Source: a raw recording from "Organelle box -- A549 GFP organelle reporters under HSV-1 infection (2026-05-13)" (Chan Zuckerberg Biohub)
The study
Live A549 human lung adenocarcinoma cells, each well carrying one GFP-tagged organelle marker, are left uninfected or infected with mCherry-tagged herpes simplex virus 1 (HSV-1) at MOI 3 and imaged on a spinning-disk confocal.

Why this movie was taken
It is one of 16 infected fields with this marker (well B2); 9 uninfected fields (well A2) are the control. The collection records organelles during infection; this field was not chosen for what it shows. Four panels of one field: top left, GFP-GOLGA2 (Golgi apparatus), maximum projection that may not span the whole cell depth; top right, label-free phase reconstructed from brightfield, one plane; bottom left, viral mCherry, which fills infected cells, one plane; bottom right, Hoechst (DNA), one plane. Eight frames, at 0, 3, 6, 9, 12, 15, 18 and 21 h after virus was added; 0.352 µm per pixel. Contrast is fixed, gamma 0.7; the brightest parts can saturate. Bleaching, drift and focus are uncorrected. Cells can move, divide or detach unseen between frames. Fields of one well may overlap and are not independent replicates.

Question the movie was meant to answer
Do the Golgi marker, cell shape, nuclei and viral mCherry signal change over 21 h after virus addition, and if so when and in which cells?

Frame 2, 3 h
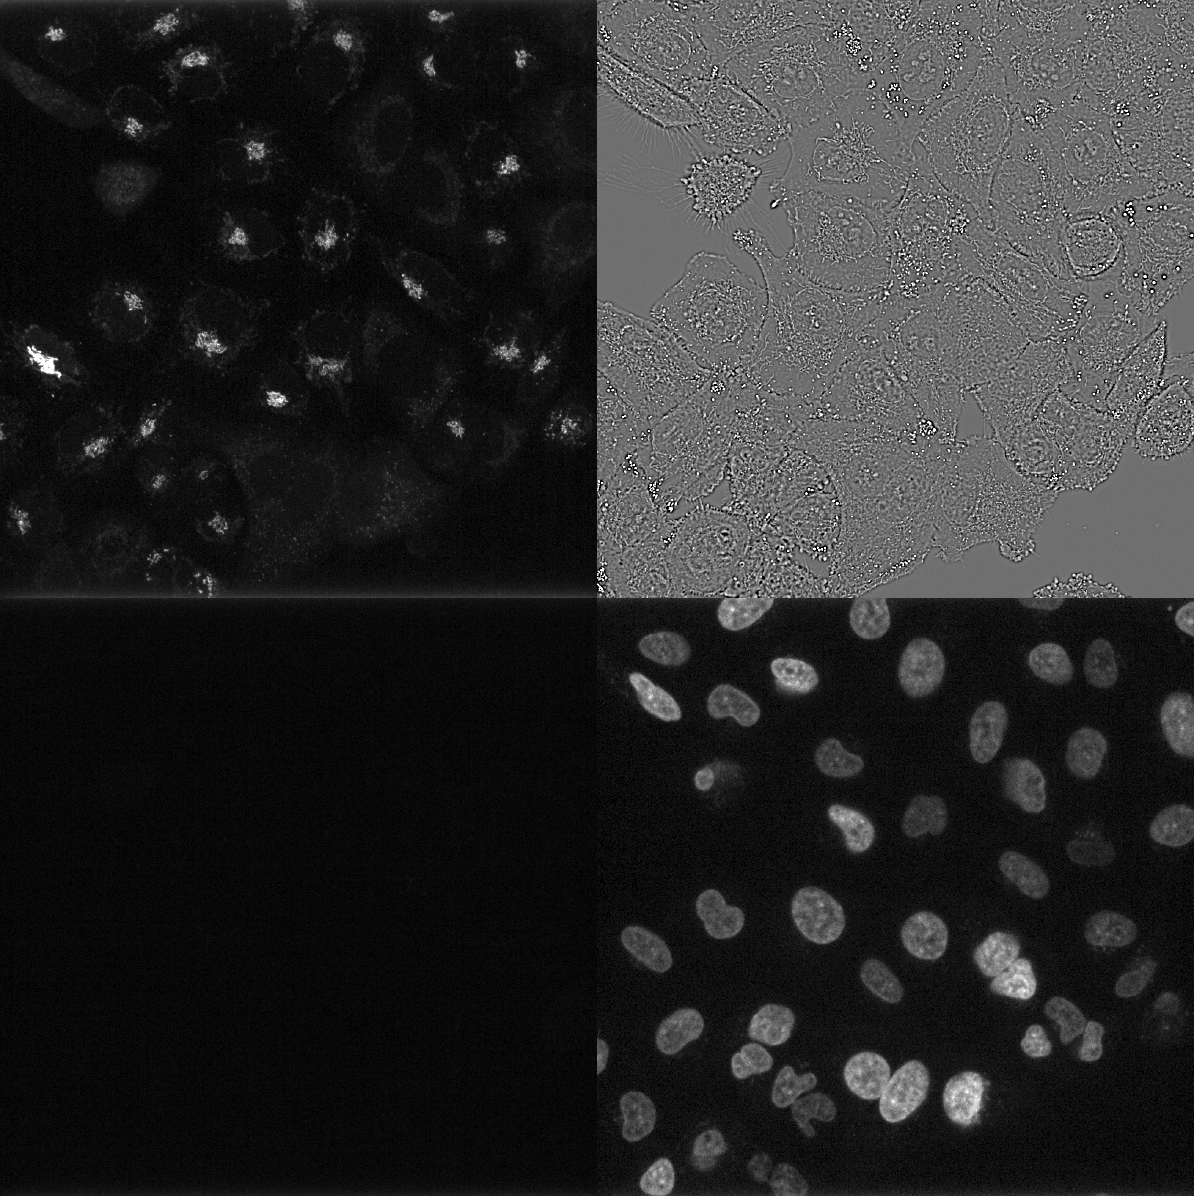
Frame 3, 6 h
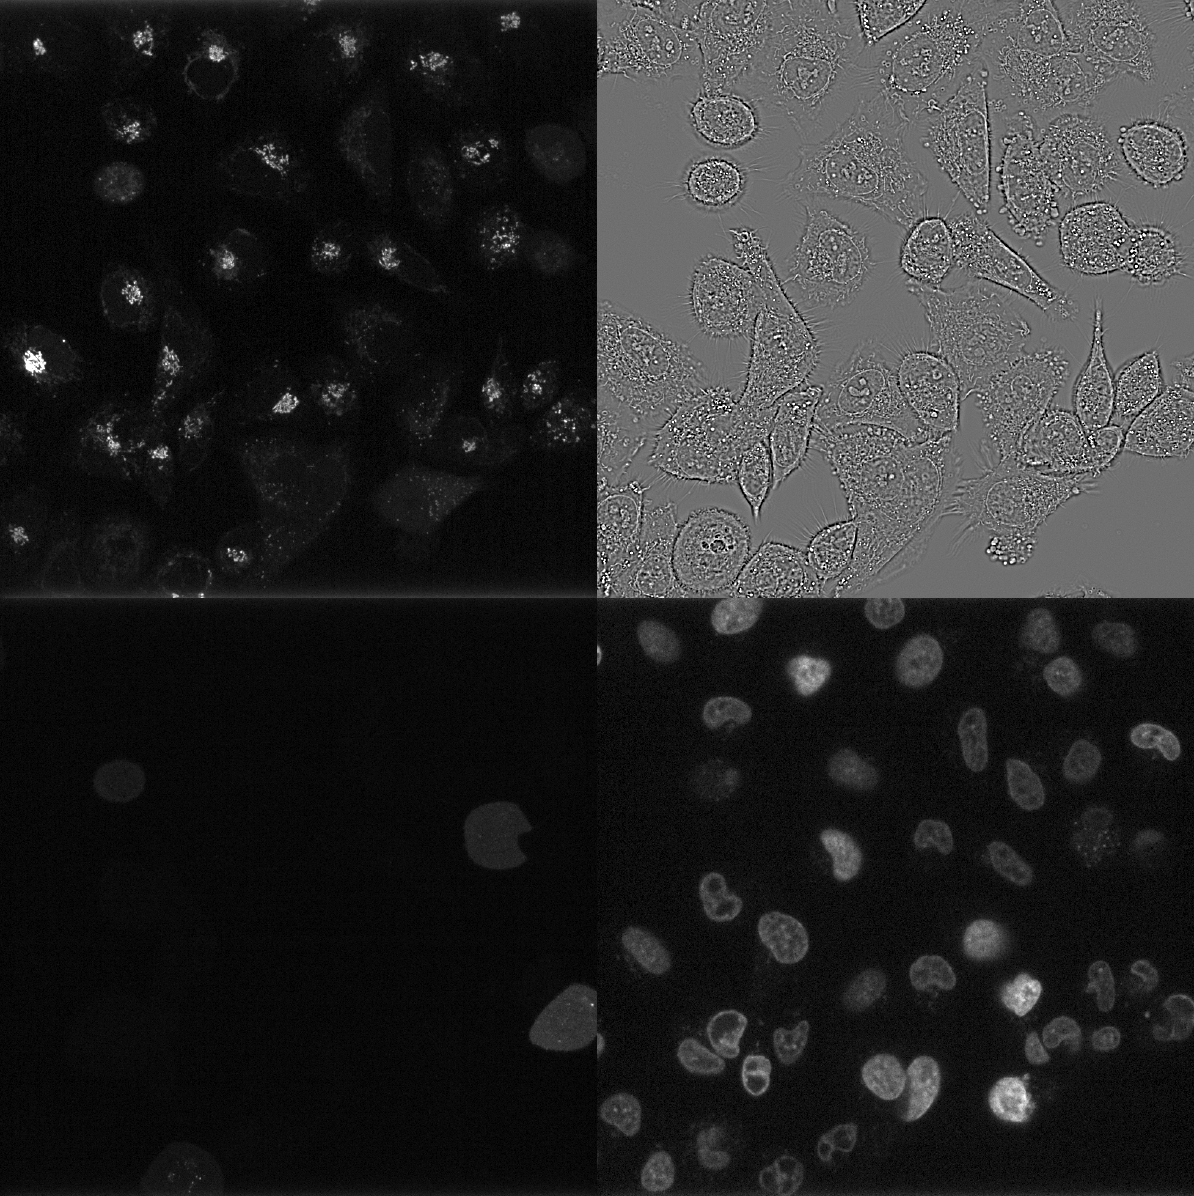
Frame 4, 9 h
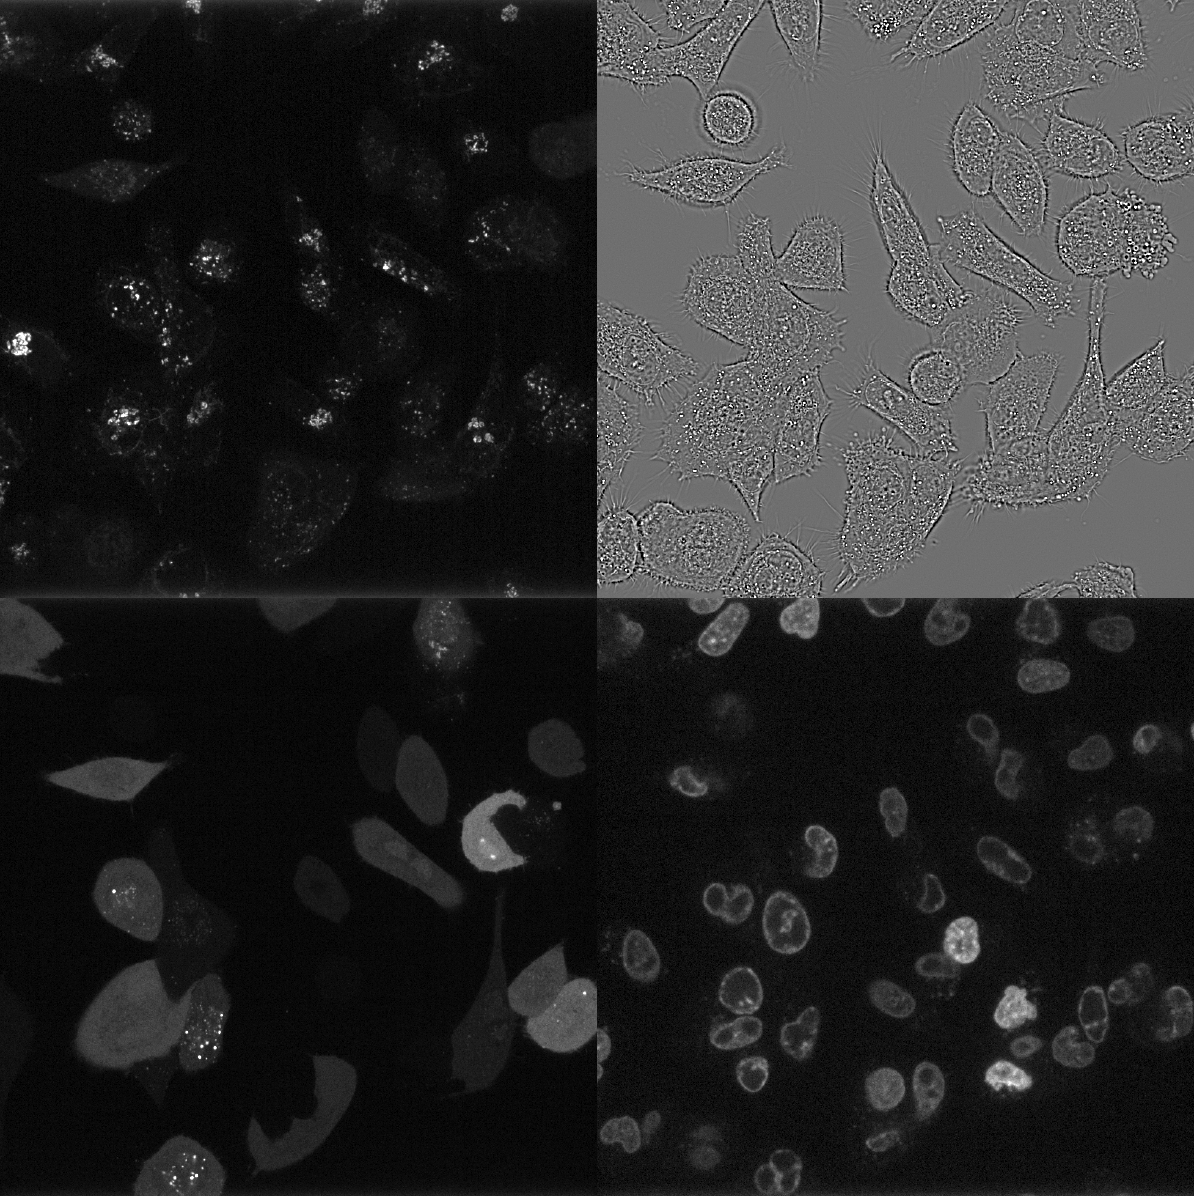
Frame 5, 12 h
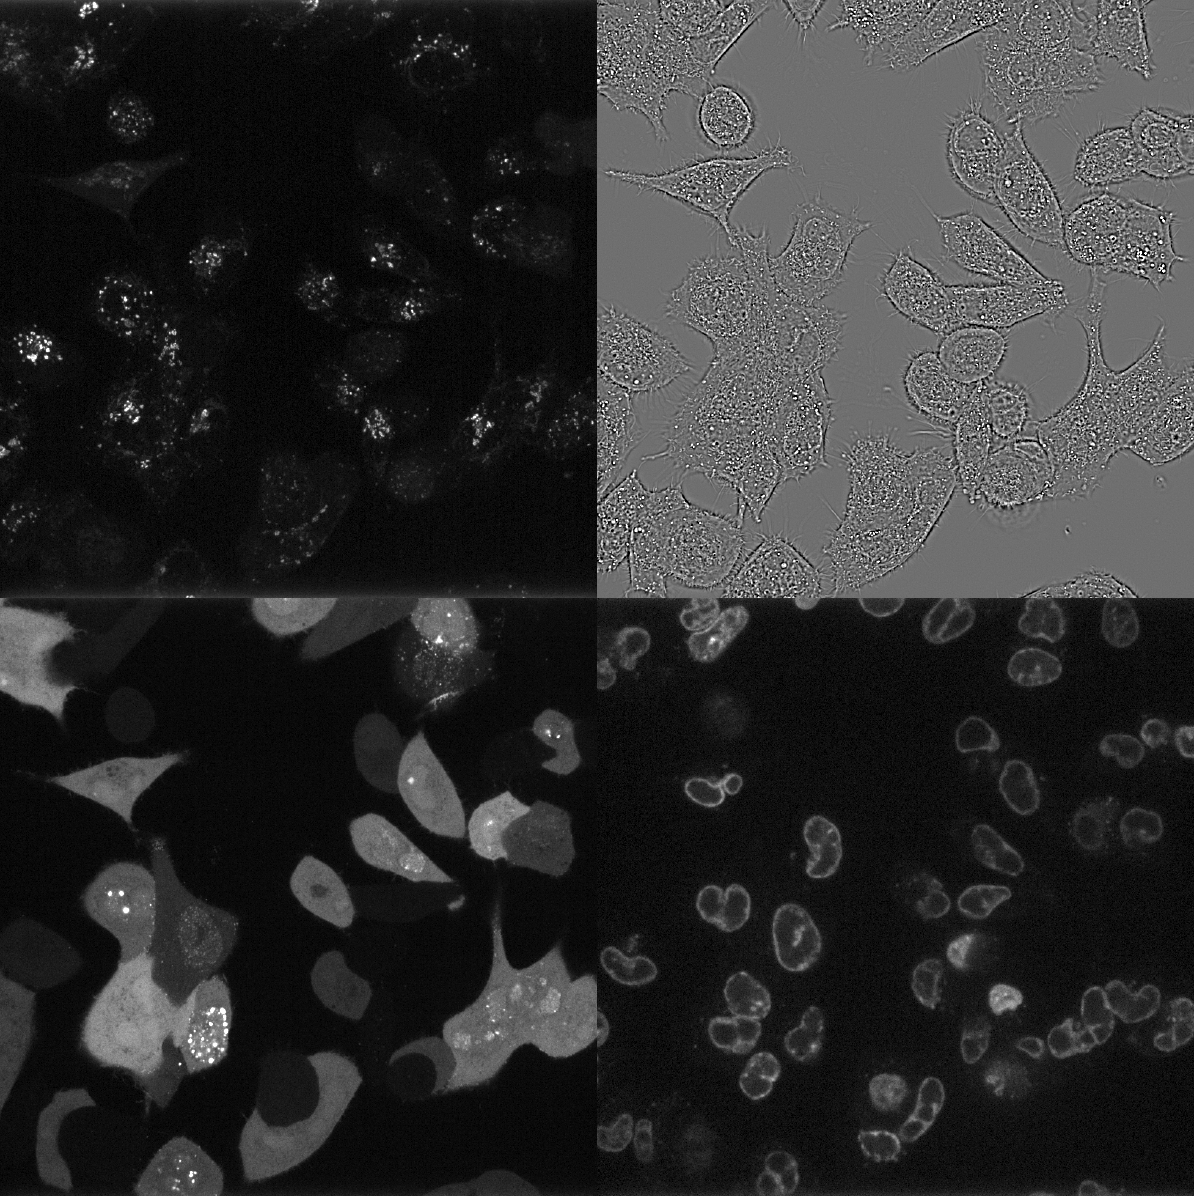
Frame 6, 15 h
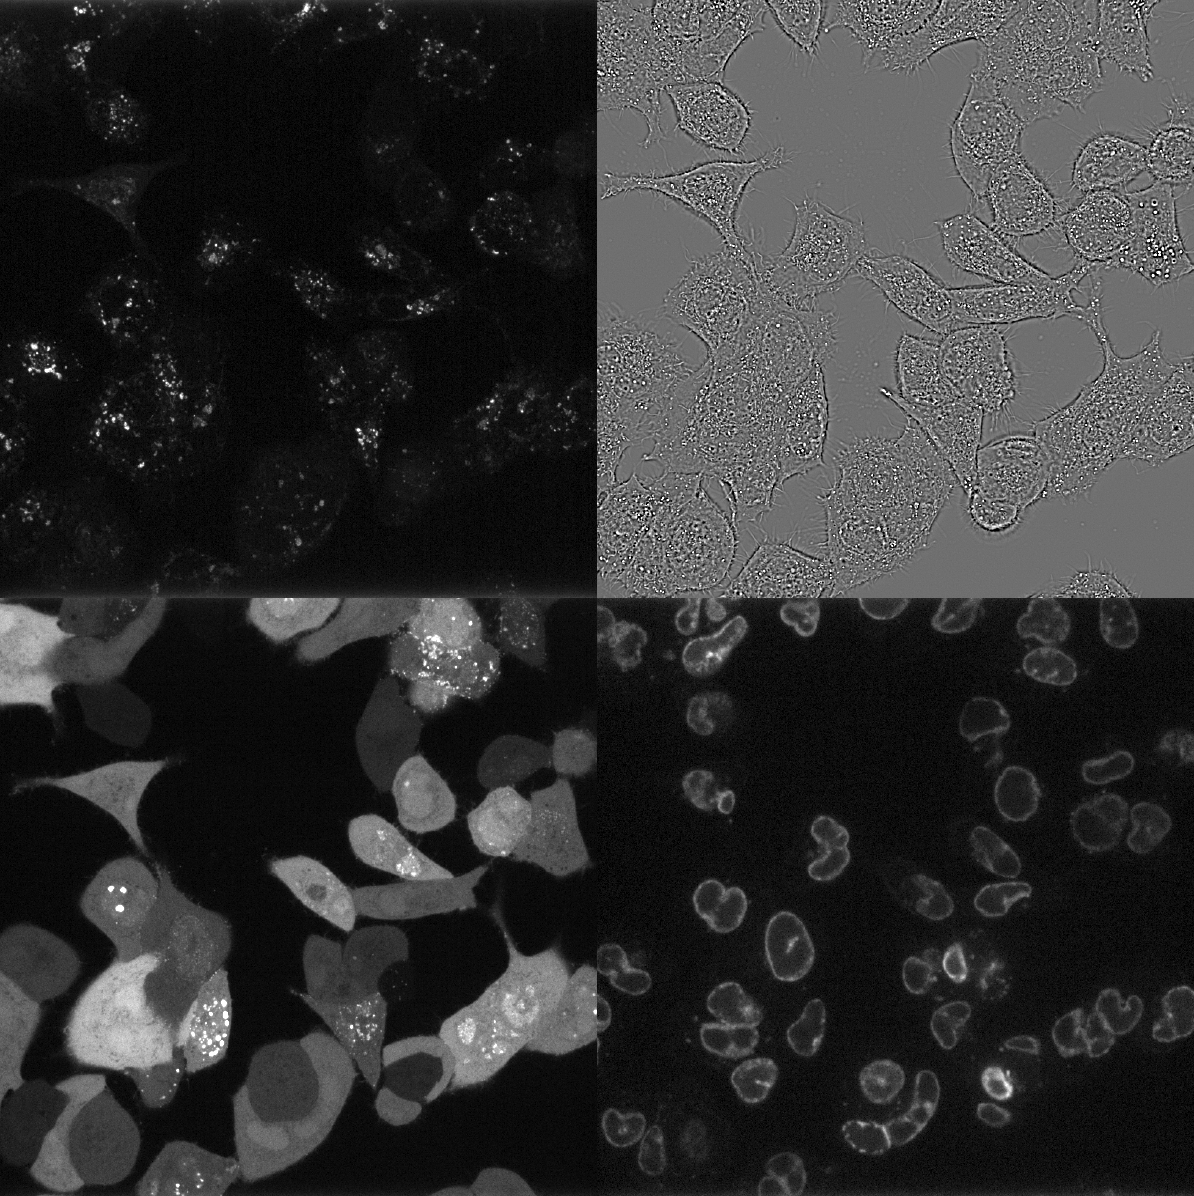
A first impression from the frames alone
The sheet retracts in one early wave although reporter onset is spread over about 12 h, then respreads as mCherry climbs. Frames: many cells round or taper by 6 h, when only about four are plainly mCherry-positive, including cells whose reporter becomes clear only at 9–15 h. Cell-free area peaks near 12 h and partly recovers while mCherry rises. Inference: the trigger is probably not late expression in each cell. It could be entry or tegument proteins, undetected immediate-early expression, a component of the inoculum, or a signal or loss of pulling support from neighbours. Recovery could be active re-adhesion or simple flattening of infected cells. The timing mismatch is less expected than ordinary cytopathic rounding.

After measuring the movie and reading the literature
Infected cells shrink back before viral reporter shows
In herpes-infected lung cell sheets, 56 of 63 cells that I scored as pulled-in at 6 hours (three fields of one well) did not yet show the virus's red reporter, while two uninfected fields kept spreading; a small later re-spreading appears in three of four infected fields, and what triggers the shrinking is untested.

The decisive tests come first: virus-free inoculum, blocked expression and fast sampling are absent from this archive, so the trigger of the shape change is untested. The one test possible, whether retracted cells turn red next, gave inconsistent answers.

What is seen is solid. In this field the cell-free area barely changes by 3 h, jumps from 14 to 33 % by 6 h, peaks at 38 % at 12 h and falls to 32 %. Only 3 of 41 nuclei are clearly red at 6 h. Of the cells I scored as retracted at 6 h in three fields of one well, 56 of 63 were undetected in red; so were 33 of 39 flat cells. Two other infected fields behave alike; B2 opens weakly and later and does not recover. Both controls keep closing. "One wave" is too strong: flat cells with nucleoli sit beside rounded ones at 6 h and dense phase texture accumulates over 3-12 h.

Could the recording produce this? Retraction is plain by eye and reversed in controls, so not from focus or scaling. But phase and mCherry are single planes, with gamma and video compression, so faint red may be missed in a dark cell. The recovery, 3-7 points, is smaller than the mask's roughly 10-point bias.

Does the mismatch rule out each cell's own viral expression? No. A fluorescent protein must be made and rise above background, and the record does not say what drives it. Sheet texture changes by 3 h in 4 of 4 infected and 0 of 2 control fields, and chromatin margination at 6 h predicts red at 9 h in 3 of 4 fields. Yet the direct link is mixed. In this field 18 of 23 retracted versus 3 of 12 flat cells were red at 9 h, but I was not blind. In two fields scored on phase before I had looked at mCherry it was 9/17 versus 8/11 and 6/13 versus 3/9; pooled p=0.12. In B12 flat cells were even redder at 12 h (p=0.027), and margination separated round from flat cells in this field only. Mislinked nuclei may blunt a true association.

My reading, inferred at about 70%, is ordinary HSV-1 cytopathic retraction ahead of a slow reporter. The nearest paper, PMC7948757, already reports asynchronous HSV-1 rounding near the early-to-late transition; PMC5671993 reports mCherry onset spread over hours. Left as new are an area curve with a small recovery in A549 and an unsettled question about rounding order. I did not find contract-then-respread for HSV-1 in the passages read, though it is cited for vaccinia.

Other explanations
1. Sheet-wide or neighbour-borne trigger not tied to each cell's viral expression, about 20%. For: 56/63 retracted cells are reporter-negative at 6 h, and shape does not predict later red in B12 or B10, reversed at 12 h in B12. Against: flat and round cells are adjacent at 6 h; main shows a link; entry alone would be expected sooner than 3-6 h (inference).
2. Inoculum or medium-change effect without virus, about 7%. For: infected and control cells come from different wells and the record names no mock inoculum. Against: universal later mCherry shows real infection, but this does not exclude it for the early shape change.
3. Imaging or display artefact, about 3% for retraction, higher for the recovery. Retraction is visible by eye and opposite in controls. Phase and mCherry are single planes: a rounded, taller cell may be cut differently, and faint mCherry can be lost under noise, gamma and video compression, so 'reporter-negative' means undetected in that plane.
4. Recovery through fusion, flattening or cells moving in rather than active re-adhesion: open. Detected nuclei stay near 40; merging outlines are seen but fusion is not shown.

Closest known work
Nearest: PMC7948757 (passages opened). Live HFF cells, ICP0/gC dual-reporter HSV-1, 3.5-9.5 h; cells usually start to round up in stage 3, when late gC appears, with strong cell-to-cell variation. Same: asynchronous rounding in roughly the same hours. Differs: no sheet-area curve or recovery, and rounding coincides with a late reporter instead of preceding the reporter. What is left as new here: an area curve in A549 with partial recovery, and rounding order that did not consistently match reporter order.
PMC5671993 (passages opened): mCherry HSV-1, Vero, MOI 5; onset varies by more than 3 h, most at 100-300 min. Same: reporter asynchrony. Differs: no shape measurement in passages read; earlier, narrower onset.
PMC6249643 (passages opened): HSV-1-GFP, HeLa, MOI 10; cytopathic effect from 8-10 h. Shrink-recover cycles shown for vaccinia, not HSV; rounding early and flattening late is cited for vaccinia.
PMC5215335 (passages opened): pUL7-pUL51 stabilises focal adhesions and slows rounding. No re-spreading in passages read.
PMC10374626 (passages opened): a fixed HeLa subpopulation with higher viral expression is smaller and rounder. Agrees with main, not with B12.
PMC5676043 (passages opened): cell state predicts HSV-1 expression; no retraction result in passages read.

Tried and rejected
Low texture thresholds (4-7) under-read late gaps (19.6 % vs 41.8 % by mCherry, main 21 h), so the mask was recalibrated against mCherry. A fixed per-cell lag looked convincing in main: two early-retracted cells read 9.48 and 9.86 at 3 h against 8.28, sd 0.46, for all nuclei. But a third early round cell read only 8.66, the brightest nuclei reach 9.95 (possibly the same cells), and the 6-to-9 h link failed in B12 and B10. Automated texture as a shape score for linkage gave rho 0.59 in main but -0.03, 0.02 and 0.22 elsewhere. The rim index is inconsistent at single times (B2 3 h rho -0.48; B12 18 h -0.36). Shape scoring was by one eye, ambiguous cells were left out in B12 and B10, and mCherry is the nuclear median. Links are nearest-neighbour within 35 px, cover 78-85% of nuclei at 6-9 h, and some are probably wrong (main flat cell 4 to a bright cell), which can blunt associations. Folder 'other8', of unknown origin, was not used.

